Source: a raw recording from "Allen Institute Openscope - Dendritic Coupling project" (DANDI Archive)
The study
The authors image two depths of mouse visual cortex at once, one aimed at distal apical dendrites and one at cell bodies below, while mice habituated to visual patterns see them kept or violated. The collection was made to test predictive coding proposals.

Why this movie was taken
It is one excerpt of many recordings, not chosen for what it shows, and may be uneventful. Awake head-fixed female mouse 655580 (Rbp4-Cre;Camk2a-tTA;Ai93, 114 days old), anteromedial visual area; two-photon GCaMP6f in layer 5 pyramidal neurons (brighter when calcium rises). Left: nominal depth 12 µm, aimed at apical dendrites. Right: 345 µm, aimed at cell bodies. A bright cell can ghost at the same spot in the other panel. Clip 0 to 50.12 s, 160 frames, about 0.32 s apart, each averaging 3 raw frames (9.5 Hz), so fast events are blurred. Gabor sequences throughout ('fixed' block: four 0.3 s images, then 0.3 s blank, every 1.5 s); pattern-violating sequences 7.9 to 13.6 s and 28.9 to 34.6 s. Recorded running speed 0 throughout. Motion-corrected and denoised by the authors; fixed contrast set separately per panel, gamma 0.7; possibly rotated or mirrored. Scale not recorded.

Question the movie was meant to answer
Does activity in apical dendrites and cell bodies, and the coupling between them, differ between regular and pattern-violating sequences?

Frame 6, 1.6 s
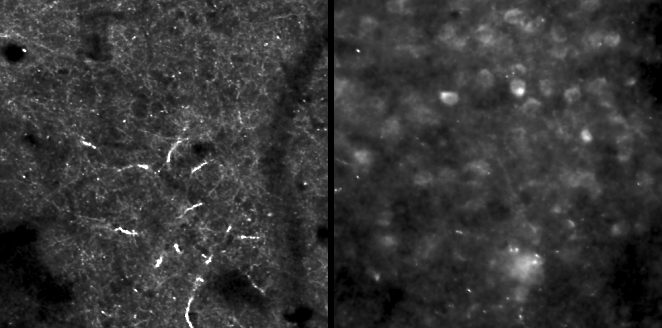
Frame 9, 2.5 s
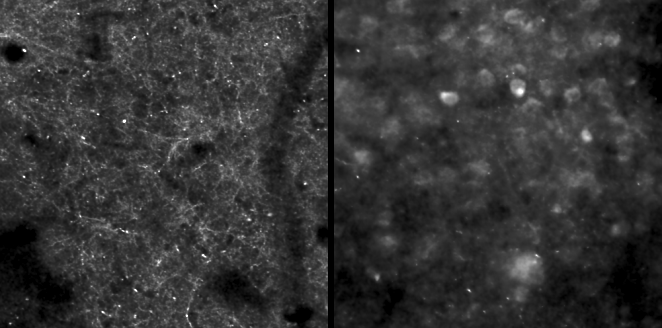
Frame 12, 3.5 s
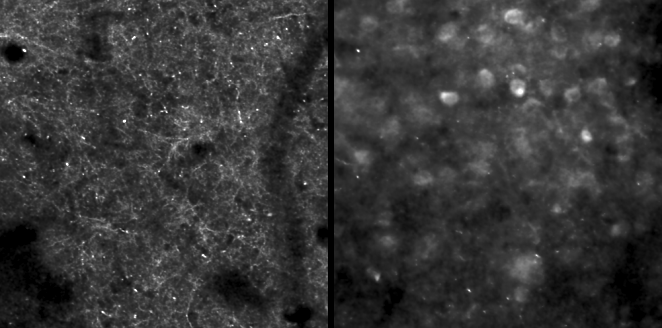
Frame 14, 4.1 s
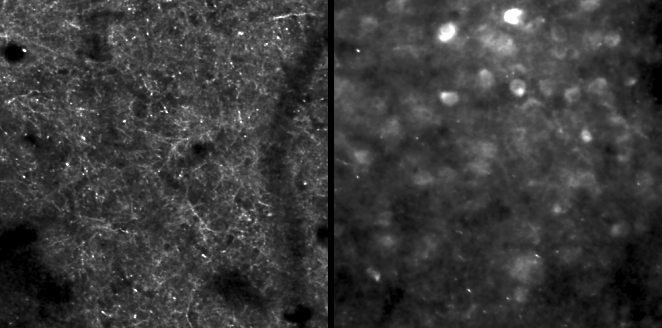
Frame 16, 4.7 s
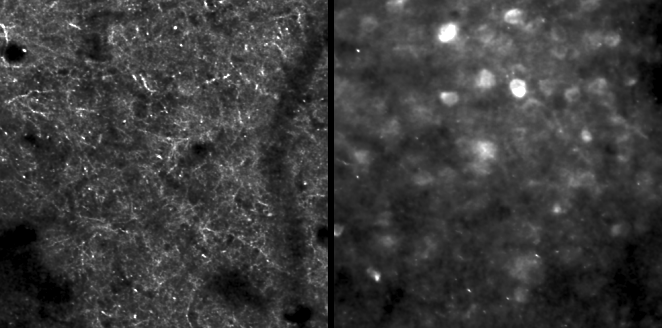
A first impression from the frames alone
Tuft recruitment may depend on burst size in one layer 5 cell. Frames: the patch rises strongly at 1.6 to 1.9 s with many tuft branches, then at about 12 s and 40 s to roughly 40% and 20% of that height, while nearly all those branches stay dark. Known: back-propagating spikes attenuate along the trunk, and in other work many somatic events fade before the tuft. Inference: if these branches are this cell's tuft, there is a threshold between weak and strong bursts. Parentage is unproven, and the patch is out of focus.

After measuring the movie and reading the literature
Surface branches lit only with biggest deep flashes
In one mouse, one blurred deep cell-like spot flashed strongly twice, on two days, each time together with the same surface branches, while its three weaker flashes left those branches dark, apart from one segment once.

Three tests the claim needs could not be run: tracing the trunk, reading the undenoised files, and counting all events of this cell in the full session. A fourth, whether soma-level signal size at each moment predicts tuft recruitment, was run and went against a simple threshold.

A layer 5 pyramidal neuron sends one trunk to the cortical surface, where it branches into a tuft. The first reader saw a blurred deep patch brighten three times, with many surface branches lit only at the strongest.

That is real. The patch rises by 112, 47 and 36 raw units at 1.9, 12.0 and 40.0 s with one footprint. Seventeen branch segments rise by 214 at the first event and by 1.4 and 3.8 at the others, where proportionality predicts 90 and 69. One of 17 responds modestly at 40 s. Picking branches at the big event did not cause this: a mask drawn on another day gives the same result.

In a clip five days earlier the same patch reappears (footprint r 0.98). Its one large event lights the same branches, overlapping 50% against at most 15% for 268 shifts; its one weak event lights none. A third session had neither. The count is one cell in one mouse: 2 of 2 large events lit, 3 of 3 weak ones dark bar that segment. Common ownership is a strong inference. Two faint deep sources also rise with the big events.

That size decides is less sure. The lit event being the largest on both days has a chance of 1/6. At frame 5 the branches glowed with the patch at 36, while at frame 38 it stood at 51 and rose faster with branches dark. The branches also peak one to two frames before the patch. An event begun in the tuft would fit, as would faster dendritic kinetics. Other deep sources had large events with few surface segments lit, so nothing is claimed for other cells.

Processing matters. Three raw frames are averaged per frame, blurring order, and denoising leaves a pedestal of about 3 to 10% out to about 30 raw frames either side of bright surface events. These could distort onsets and hide very small tuft signals; they could not produce or erase a 90-unit response. Excerpting leaves only five events.

Francioni and colleagues (PMC6974354) already reported that about 40% of layer 5 somatic events, mostly small, fade before the tuft, and that tuft events are tuft-wide. What remains new is a paired case in another area, refound after five days. No paper on this dataset was found.

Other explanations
1. Tuft-driven: strong top-down input starts a tuft event that raises somatic firing. About 40%. For: branches peak 1 frame (day 114) and 2 frames (day 109) before the patch; frame 5 against frame 38. Against: thin dendrites have faster kinetics. Not separable here.
2. Another cell owns the branches: about 10%. For: no trunk; patch defocused; a faint deep source at the field edge (y190 x0) also brightens at frames 7 and 128, and a spot at y223 x237 rises in both big events (27 and 57 units), perhaps a ghost or a trunk. Against: patch rise is far larger on both days and the branch set recurs.
3. Graded relation steepened by indicator non-linearity: about 20%. A power of about 3.0 (40 s) to 4.5 (12 s) would be needed; 2.3 predicts 29 and 16, against 1.4 and 3.8. Assumes a linear patch.
4. Denoiser removed weak tuft signals: about 8%. A 20-unit single-segment rise survived at 40 s; undenoised data are not available here.
5. Focus, motion or crosstalk: under 2% (ghost fraction about 5%).
Rivals overlap; figures are not exclusive.

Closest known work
Nearest: PMC6974354 (Francioni 2019; opened). Same: in awake V1 layer 5 cells about 40% of somatic events fade before the tuft, small ones more often; tuft events are tuft-wide, about 3% branch-specific; some relatively large somatic events also fail; ex vivo, distal signals need somatic firing above about 50 Hz. Differs: V1 not AM, mainly GCaMP6s, semi-simultaneous planes about 170 um apart with soma-to-tuft loss estimated across steps, identified cells. Left as new: a soma-level and tuft pair about 330 um apart in AM, refound five days later with the same pattern. No new principle.
PMC10860604 (opened in part): related stimuli, separate populations.
PMC13537764 (opened in part): frontal L5 tufts and somata, somatic rates higher than tuft rates; no paired cell in the passages read.
Beaulieu-Laroche 2019 and Larkum 1999 known only as cited in PMC6974354; not opened.

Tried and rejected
Focus loss, drift, floor clipping and ghosts: rejected. Different cells behind the three patch events: rejected by footprint. Selection of branches at the big event: rejected with the other day's mask. Weak day-109 branch glow from frame 88 (about +21 with patch +11): set aside as denoiser pedestal, since it starts about 10 frames before the burst; this is an inference, not checked in raw data. The day-109 shoulder at frame 115 is not a separate patch event (footprint r -0.10). Generality: 32 deep sources in the main clip and 48 on day 109 were listed (printout cut before day 107). Most large events coincide with others, so tufts cannot be assigned. Several large, fairly isolated deep events had 0 to 4 lit surface segments (main y146 x190, 91 units, 0; y136 x251, 128 units, 4), so a large event lighting the tuft is not a rule I can extend to other cells. A check's main-clip and own-mask numbers were spoiled by a mask bug and are replaced by a check. No link to pattern violation is claimed: the big event fell in a regular stretch, the 12 s one in a violating stretch.

